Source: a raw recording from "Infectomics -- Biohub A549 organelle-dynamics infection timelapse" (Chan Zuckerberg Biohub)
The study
Live A549 human lung adenocarcinoma cells carrying a fluorescent reporter are filmed on the Mantis label-free and light-sheet microscope, uninfected or infected with Zika or dengue virus.

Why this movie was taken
It is one of many fields in a collection made to follow organelle markers over time with and without infection; nobody chose it for what it shows. Here dengue virus was given at MOI 5. Top panel: light-sheet fluorescence, green = G3BP1 (cytosolic; gathers in stress granules), magenta = mCherry viral infection sensor. The record does not detail the sensor; from general knowledge, flavivirus sensors of this kind are anchored in the endoplasmic reticulum and move into the nucleus once the viral protease cuts them. Bottom panel: label-free phase of the same field, one plane. 22 frames, 27.8 min apart, from 5 to 14.73 h after infection (taking the archive's time as that of the first frame); 0.190 µm per pixel. Fluorescence is a projection that may not span the cells' whole depth, shown with gamma 0.7 and fixed contrast; the brightest parts can saturate. Bleaching, drift and focus are uncorrected. Fields of one well may overlap. Uninfected fields were filmed for comparison.

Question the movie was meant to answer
Do the distributions of G3BP1 and the sensor, and the cells' appearance in phase, change over these hours, and if so in which cells and when?

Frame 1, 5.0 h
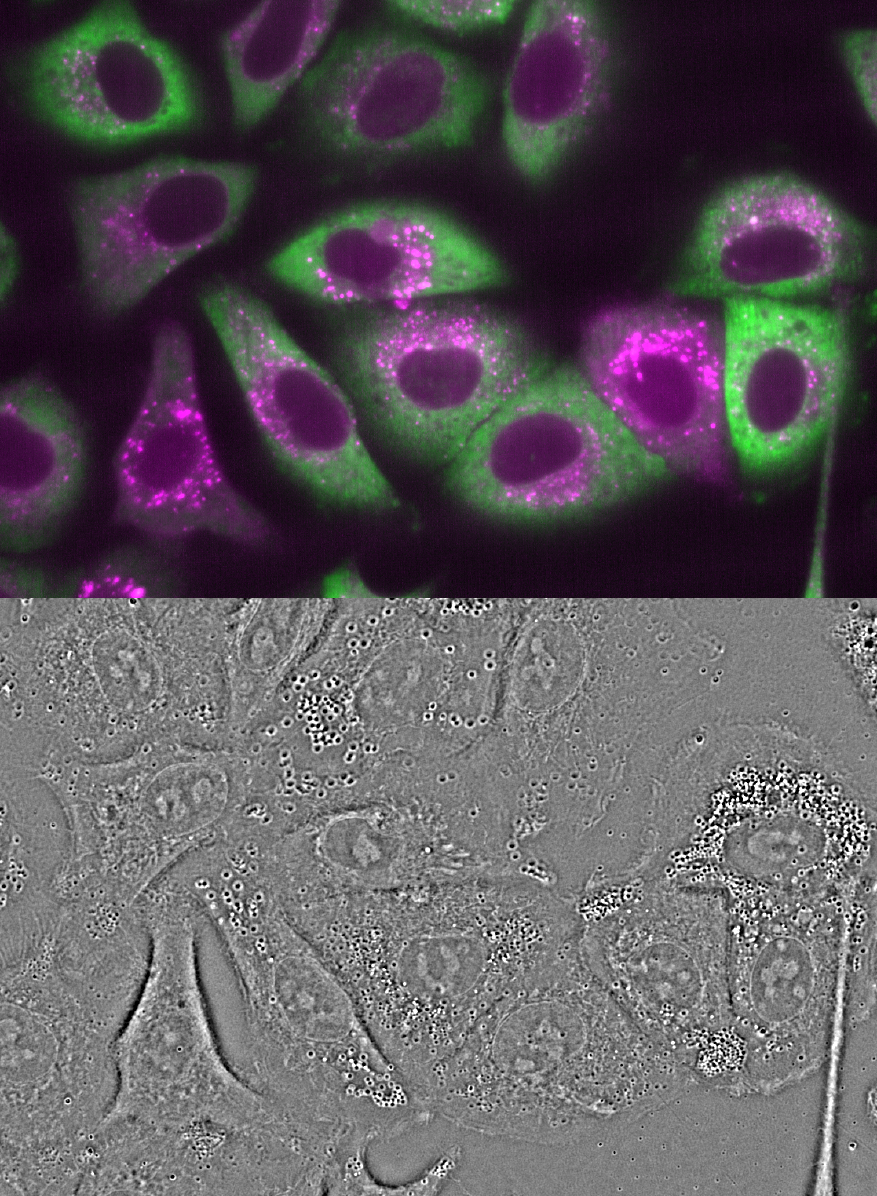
These A549 lung carcinoma cells are five hours into exposure to dengue virus. Dengue translates its RNA genome at the endoplasmic reticulum and replicates it in remodelled ER membranes. The movie asks whether two host readouts respond. G3BP1 is an RNA-binding protein that condenses into stress granules when translation initiation stalls, although in other work flaviviruses often suppress this. The sensor should sit on the ER until the viral protease NS2B-NS3 cuts it, then enter the nucleus.

For now the cells look unstressed. G3BP1 is spread through the cytoplasm and excluded from nuclei, with no clear stress granules, so its level differs between cells but its state does not. The sensor lies around the nucleus as haze and bright puncta, which are probably lysosomes or aggregates holding mCherry rather than ER. Nuclei carry only a weak sensor signal, made conspicuous by the absence of G3BP1. It is stronger in a few sensor-rich, G3BP1-poor cells, but without an earlier frame this may simply reflect expression, so it is not evidence of cleavage.

In phase, nuclei have smooth outlines and distinct nucleoli, and the cells are spread. Dense round granules, probably lipid droplets, crowd some cells. Which cells are infected cannot yet be told.

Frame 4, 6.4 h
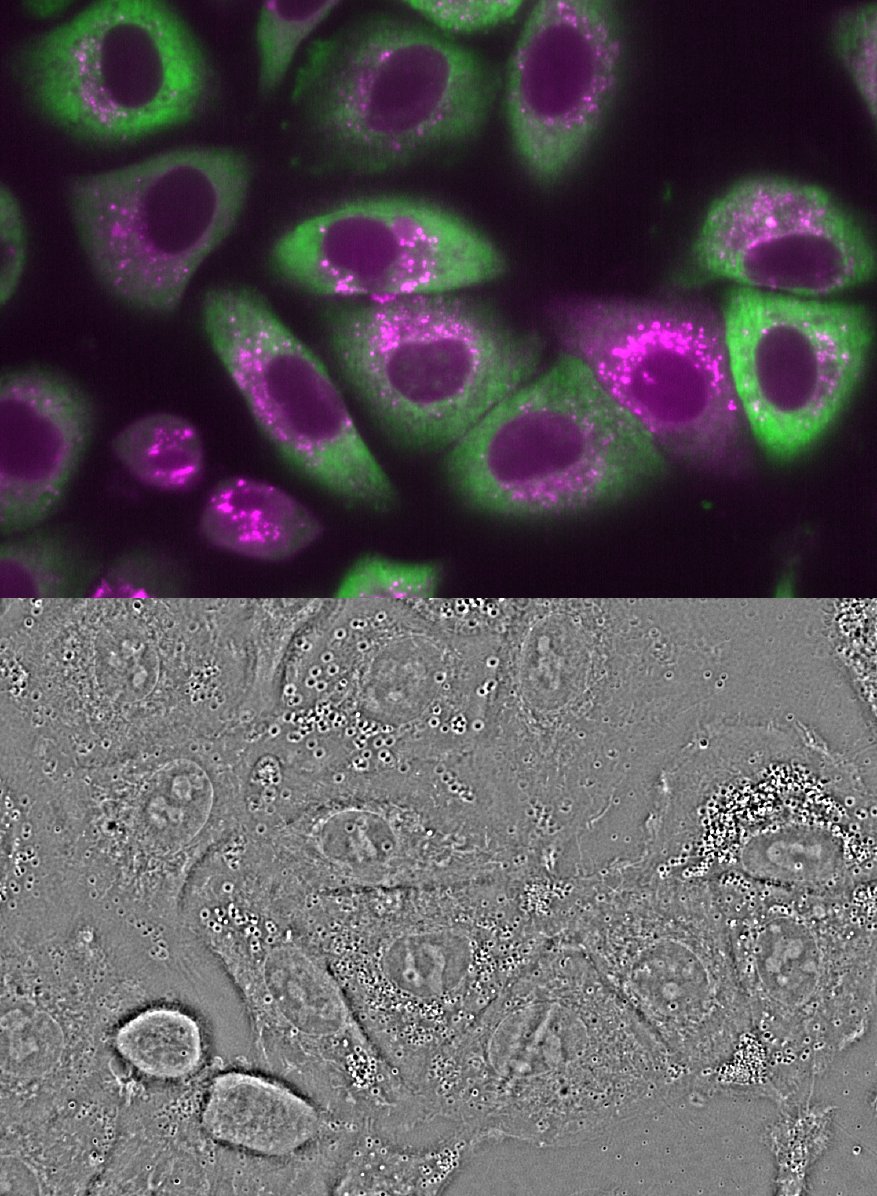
The sensor-rich, G3BP1-poor cell has completed mitosis. It lost its spread, tapered shape and rounded up by 5.5 h, leaving thin retraction fibres attached to the substrate, and was two rounded daughters by 5.9 h. At 6.4 h the daughters have moved apart and the lower one is lengthening, though both remain thick and refractile in phase, so respreading has only begun. The sensor's bright puncta went to both daughters, as expected if lysosomes or aggregates are shared out passively with the cytoplasm. In the rounded mother the nucleus no longer stood out, consistent with nuclear envelope breakdown, so mixing of sensor there would not mean protease cleavage.

This cell was therefore still able to cycle, which neither proves nor excludes infection. In its neighbours G3BP1 stays diffuse with no stress granules, and the sensor shows no convincing shift into nuclei. Either the viral protease is still too scarce to register, or these cells are uninfected.

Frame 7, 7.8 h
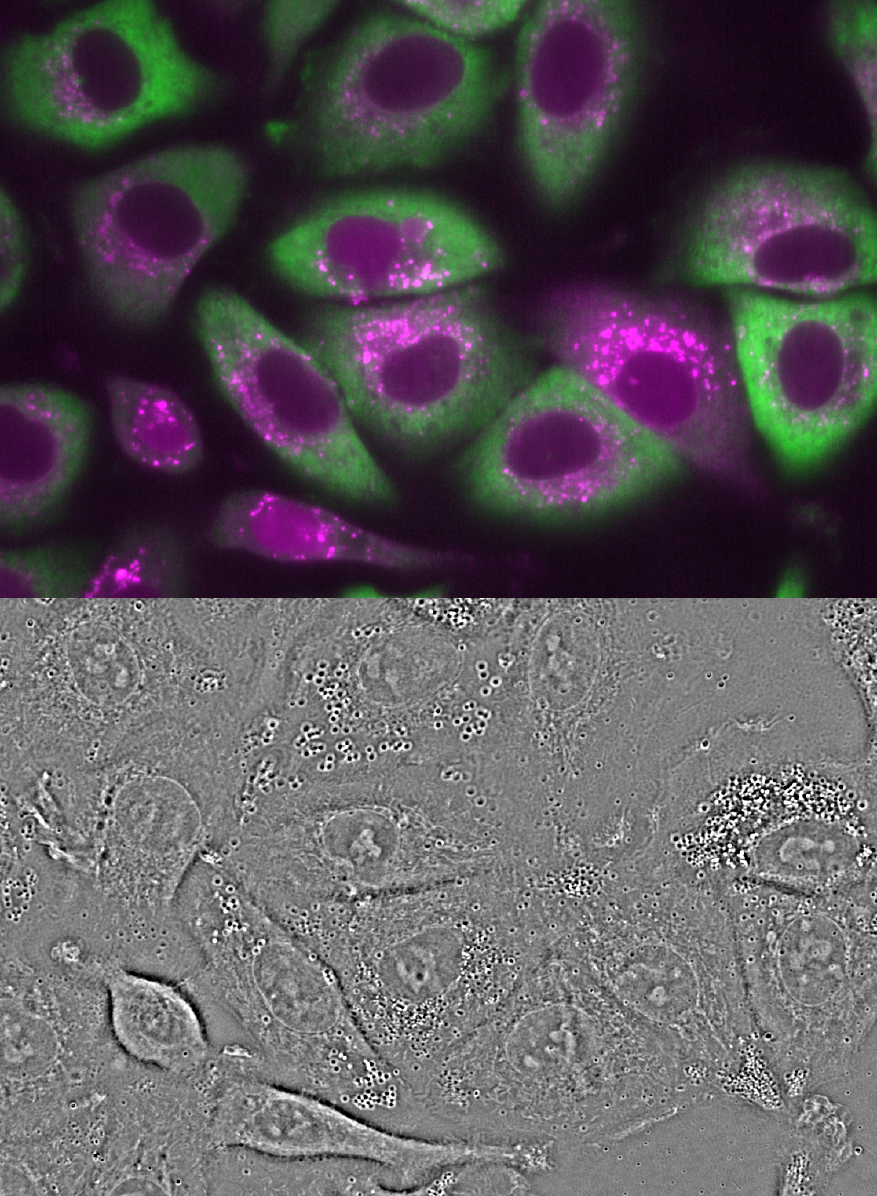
The two daughters are leaving mitosis and returning to interphase. The lower one has flattened along one axis and extended a long, tapering process, while the upper one went from round to triangular to spindle-shaped and remains thick. They are probably rebuilding adhesions and actin at different rates.

By 7.3 h both daughters have a distinct nucleus with more diffuse sensor than the surrounding cytoplasm, while the puncta lie mostly around it. This fits nuclear envelope reassembly and renewed import of soluble sensor or mCherry. Because the mother already had nuclear signal, this need not reflect viral cleavage.

The lens-shaped neighbour is a better candidate. Between 6.9 and 7.8 h its nucleus gains about a third in sensor while diffuse sensor in its cytoplasm falls by about a fifth, as if sensor were moving from one to the other. A small body beside the nucleus, which excludes G3BP1 and may be a nuclear bud, a micronucleus or a vacuole, was already brighter in sensor than the nucleus and does not brighten with it. G3BP1 stays diffuse, as in the other cells, so no stress granules are evident.

In the cell left of it, nucleoli have become indistinct within a rounder nucleus, possibly early prophase, though a focus change could do this.

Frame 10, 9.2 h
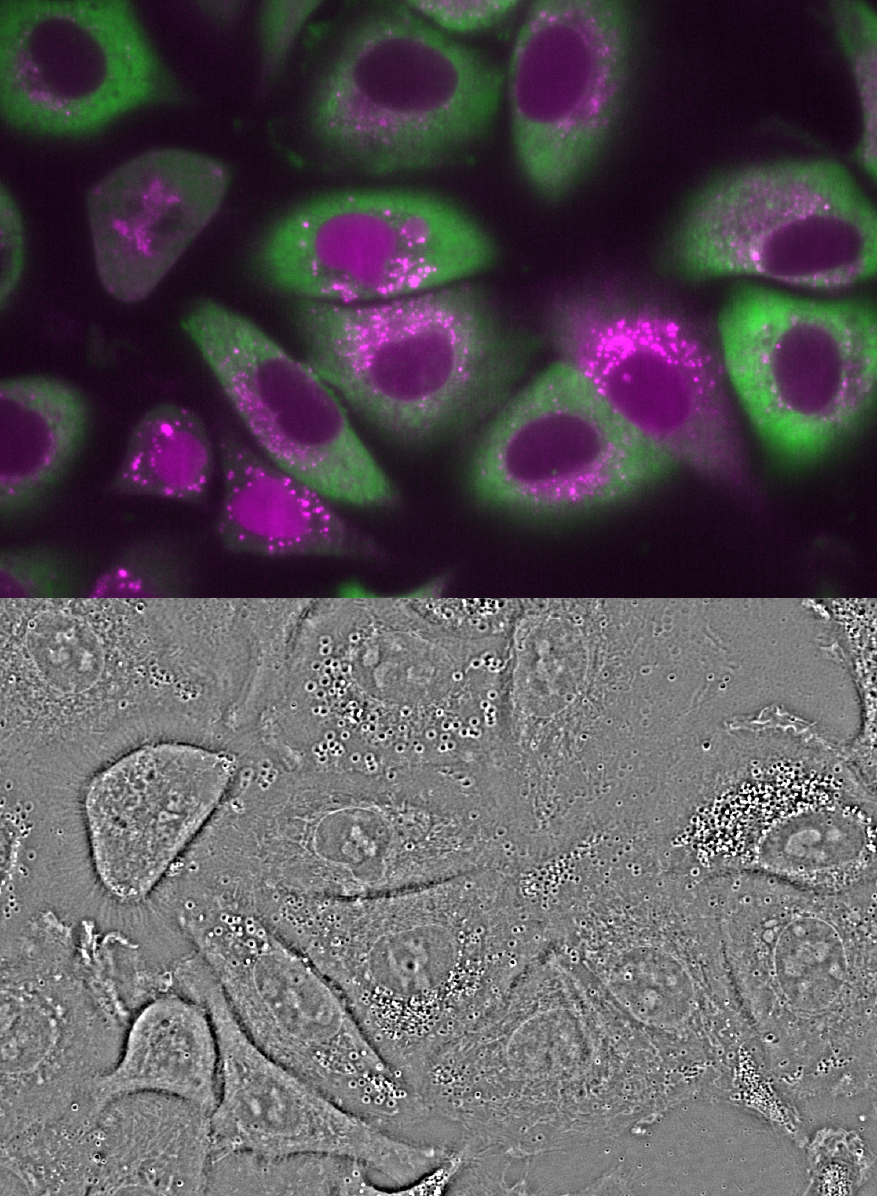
The cell left of the lens-shaped neighbour has entered mitosis, which supports the earlier suspicion of prophase. Its nucleus was intact at 8.7 h. By 9.2 h the nuclear outline is gone, diffuse G3BP1 pervades the cell, and the body has contracted and thickened, leaving fine retraction fibres. Its sensor-bearing membranes or puncta have gathered into two joined central clusters, probably around the spindle poles, with darker areas beside them that may be chromosomes. This is mitotic reorganisation, not stress granule formation or evidence of protease cleavage.

The lens-shaped cell's nucleus has kept brightening without dividing, by about half since 7.8 h, while its cytoplasm loses about a third of its diffuse sensor. Gain in one compartment with loss in the other fits cleaved sensor being imported, rather than rising expression, and makes early infection more likely, though not proven. The small body beside the nucleus holds a roughly constant level, so it is not filling by the same route. The two daughters' nuclei are also sensor-rich, but recent mitosis still confounds them. The lower daughter has spread into a triangle; the upper extended a long process, then withdrew it. Elsewhere nuclei stay dim, and G3BP1 remains diffuse throughout.

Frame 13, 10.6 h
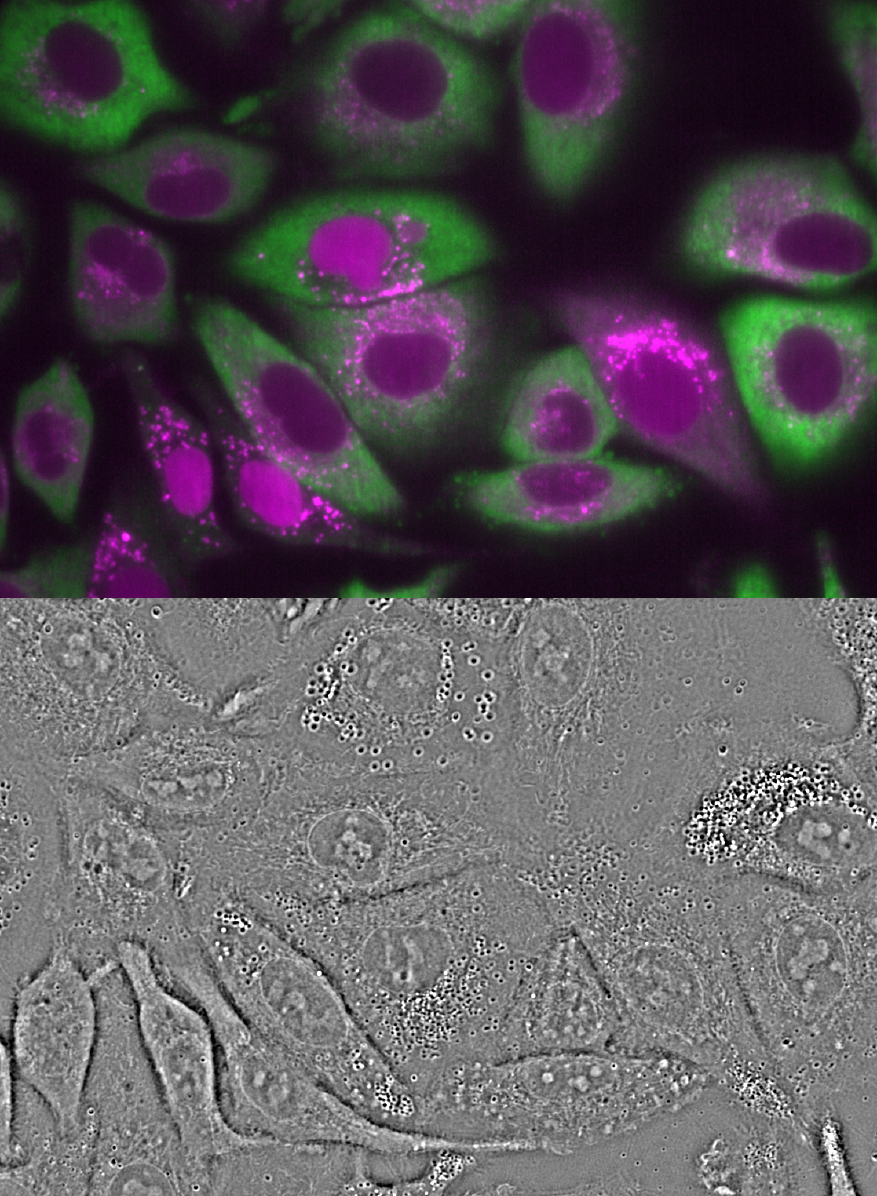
Three more cells have divided, so the culture keeps cycling about ten hours after dengue was added. The cell already in mitosis had split by 9.6 h into two violently blebbing daughters, as expected when cortical actomyosin contracts strongly around cytokinesis. They were quiet and spreading by 10.1 h. The G3BP1-rich cell below the central group went from an intact nucleus at 9.2 h to rounded at 9.6 h, with a membrane-poor central zone, probably the spindle and chromosomes. It was two daughters by 10.1 h, and a cell at the left edge followed.

These divisions serve as an internal comparison: the new daughters re-exclude G3BP1 from their nuclei, yet those nuclei stay dim in sensor. Mitosis alone therefore does not produce strongly sensor-filled nuclei. The earlier sensor-rich pair, still brightening, may reflect cleavage, though high expression and their compact shape remain alternatives. The lens-shaped cell's undivided nucleus also keeps brightening, supporting viral protease activity there. No cell shows clear stress granules.

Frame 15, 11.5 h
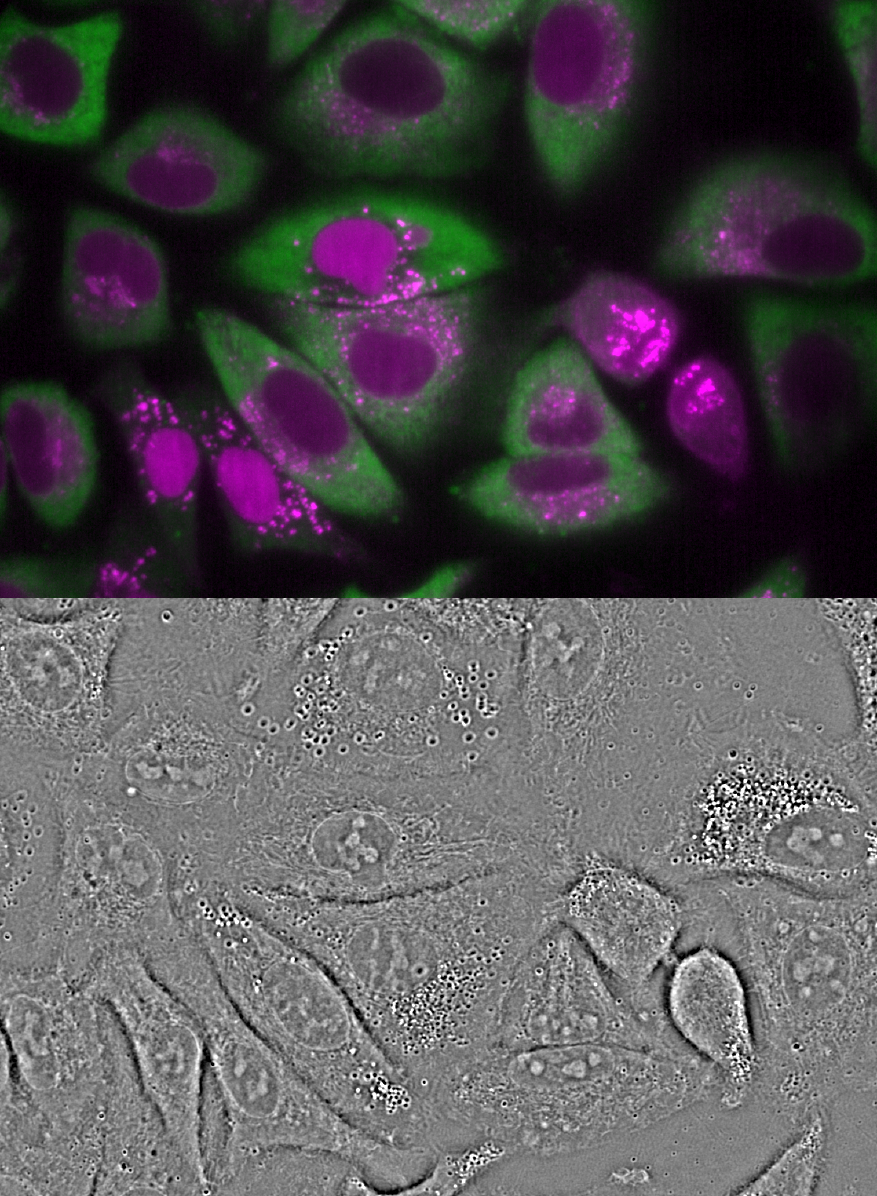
The large sensor-rich, G3BP1-poor cell has now divided. Its nucleus was intact at 10.6 h. By 11.0 h it had contracted and thickened, with diffuse sensor spread through the cell and puncta ringing a dark centre, probably chromosomes and spindle. By 11.5 h it was two rounded daughters, the upper holding more puncta, as passive partitioning allows. Neither has a clear sensor-filled nucleus yet, so they offer a better-matched test of whether high expression plus mitosis explains the earlier sensor-rich pair.

That pair has spread further, with clear nuclear outlines in phase, yet its nuclei stay strongly sensor-filled, which weakens compact shape as the explanation. The lens-shaped cell also retains its bright nucleus. The G3BP1-poor-nucleus daughters below the central group keep spreading with dim nuclei, and G3BP1 dots at the lower one's margin are probably membrane remnants, not stress granules.

The G3BP1-rich cell beside the new division dims abruptly in both markers but looks intact in phase, so light-sheet shadowing is likelier than protein loss.

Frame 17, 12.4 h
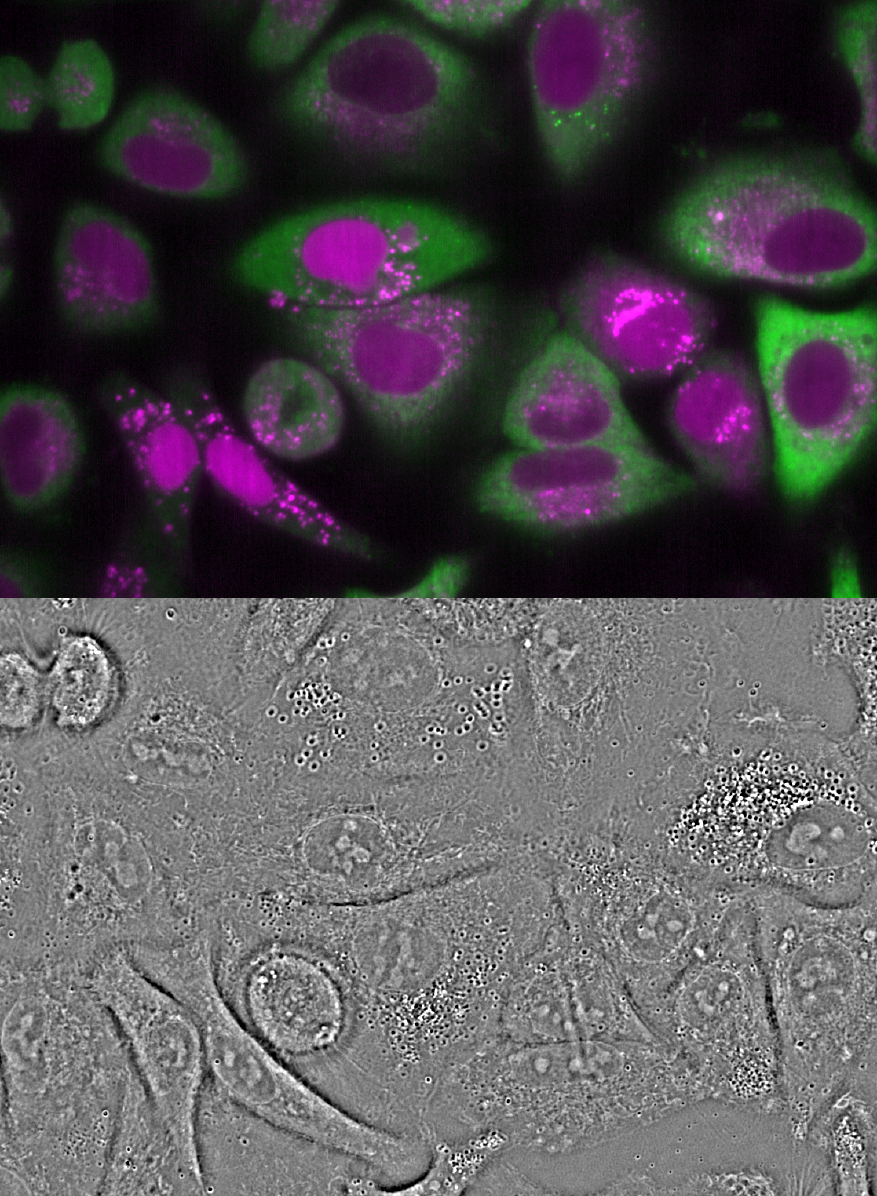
The first candidate stress granules have appeared, and in two cells. The upper cell just right of the large droplet-filled top-centre cell had diffuse G3BP1 at 11.5 h, but by 11.9 h holds sharp dots below its nucleus, brighter at 12.4 h. The lens-shaped cell, whose nucleus is already filled with sensor, shows fainter dots in its cytoplasm over the same interval. The dots do not coincide with sensor puncta, so they are not sensor bleeding into the G3BP1 signal. They would fit stalled translation initiation, although most G3BP1 stays diffuse. The upper cell's nuclear sensor has also climbed to about 1.7 times its level at 7.8 h without division, so both cells may be infected.

The newest sensor-rich daughters rebuilt nuclei by 11.9 h and flattened by 12.4 h, with nucleoli visible in phase. Their nuclei now hold more diffuse sensor than the cytoplasm, though less than the earlier pair's. High expression plus post-mitotic import may therefore explain part of that pair's signal, weakening it as evidence of cleavage; early cleavage in both remains possible.

Division continues: the upper-left cell rounded and split, and the spindle-shaped cell rounded by 12.4 h, its sensor puncta surrounding a dark centre, probably chromosomes. The G3BP1-rich cell regained both markers as its neighbour flattened, supporting shadowing.

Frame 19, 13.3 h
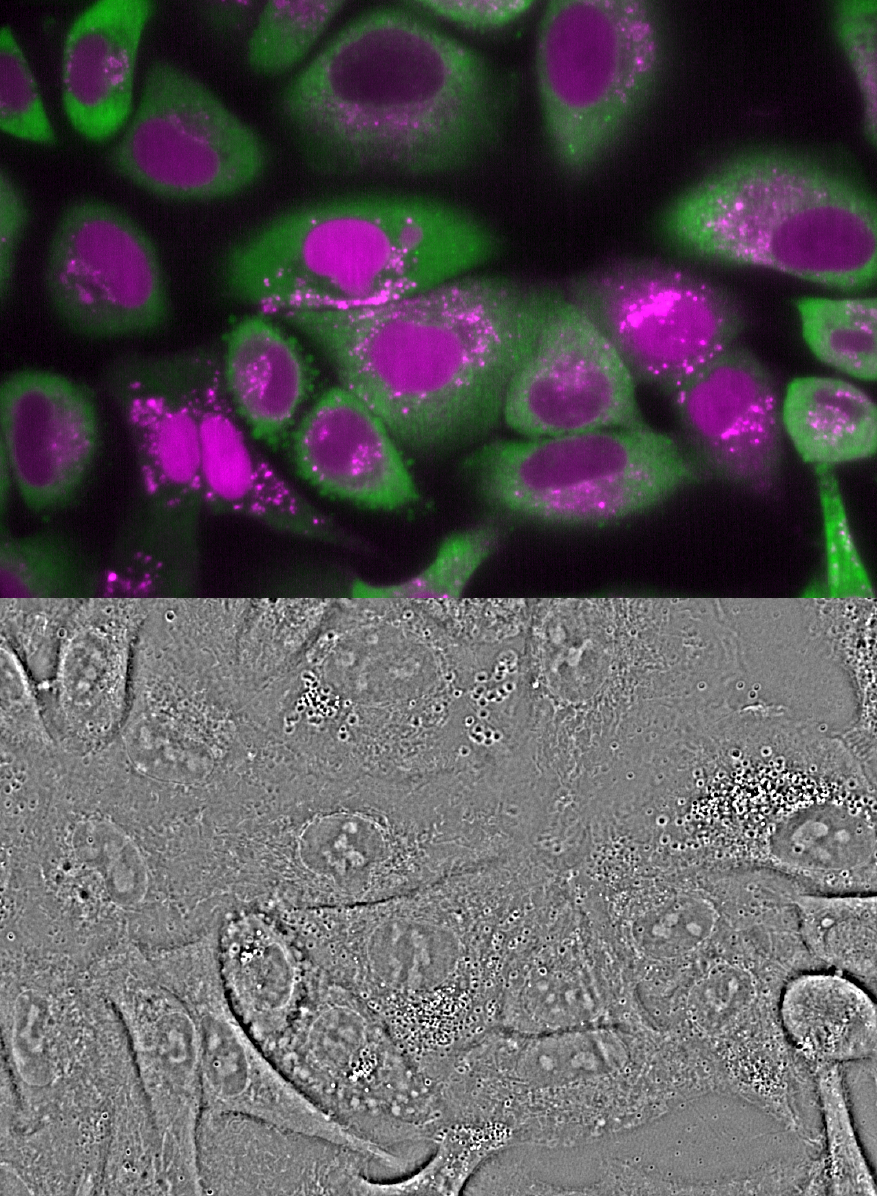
A second undivided cell may now be showing viral protease activity. The lipid-rich cell just below the lens-shaped one keeps an intact nucleus, yet that nucleus brightens in sensor at each step from 12.4 to 13.3 h, gaining about half. Import of cleaved sensor would do this without mitosis. Its cytoplasmic puncta and G3BP1 also look somewhat brighter, so a thickness or focus change may contribute. The lens-shaped cell's nucleus stays bright.

The candidate stress granules are transient. The upper cell's G3BP1 dots are still sharp at 12.9 h, when the lens-shaped cell's dots are at their clearest; by 13.3 h only a few remain in either. Assembly and loss within one to two hours fits reversible condensates better than permanent aggregates, and argues against a sustained translation arrest. In other work, dengue-infected Huh7 cells formed a few sporadically oscillating stress granules (PMC5225315), which would look much like this. Movement out of the imaged depth is less likely for two cells at once, though not excluded.

The spindle-shaped cell divided by 12.9 h, and its daughters are flattening with blebs still at their margins. The G3BP1-rich cell rounded around dark, probably chromosomal, material at 12.9 h and had split by 13.3 h. These daughters' nuclei hold only modest sensor, so division alone still does not fill them.

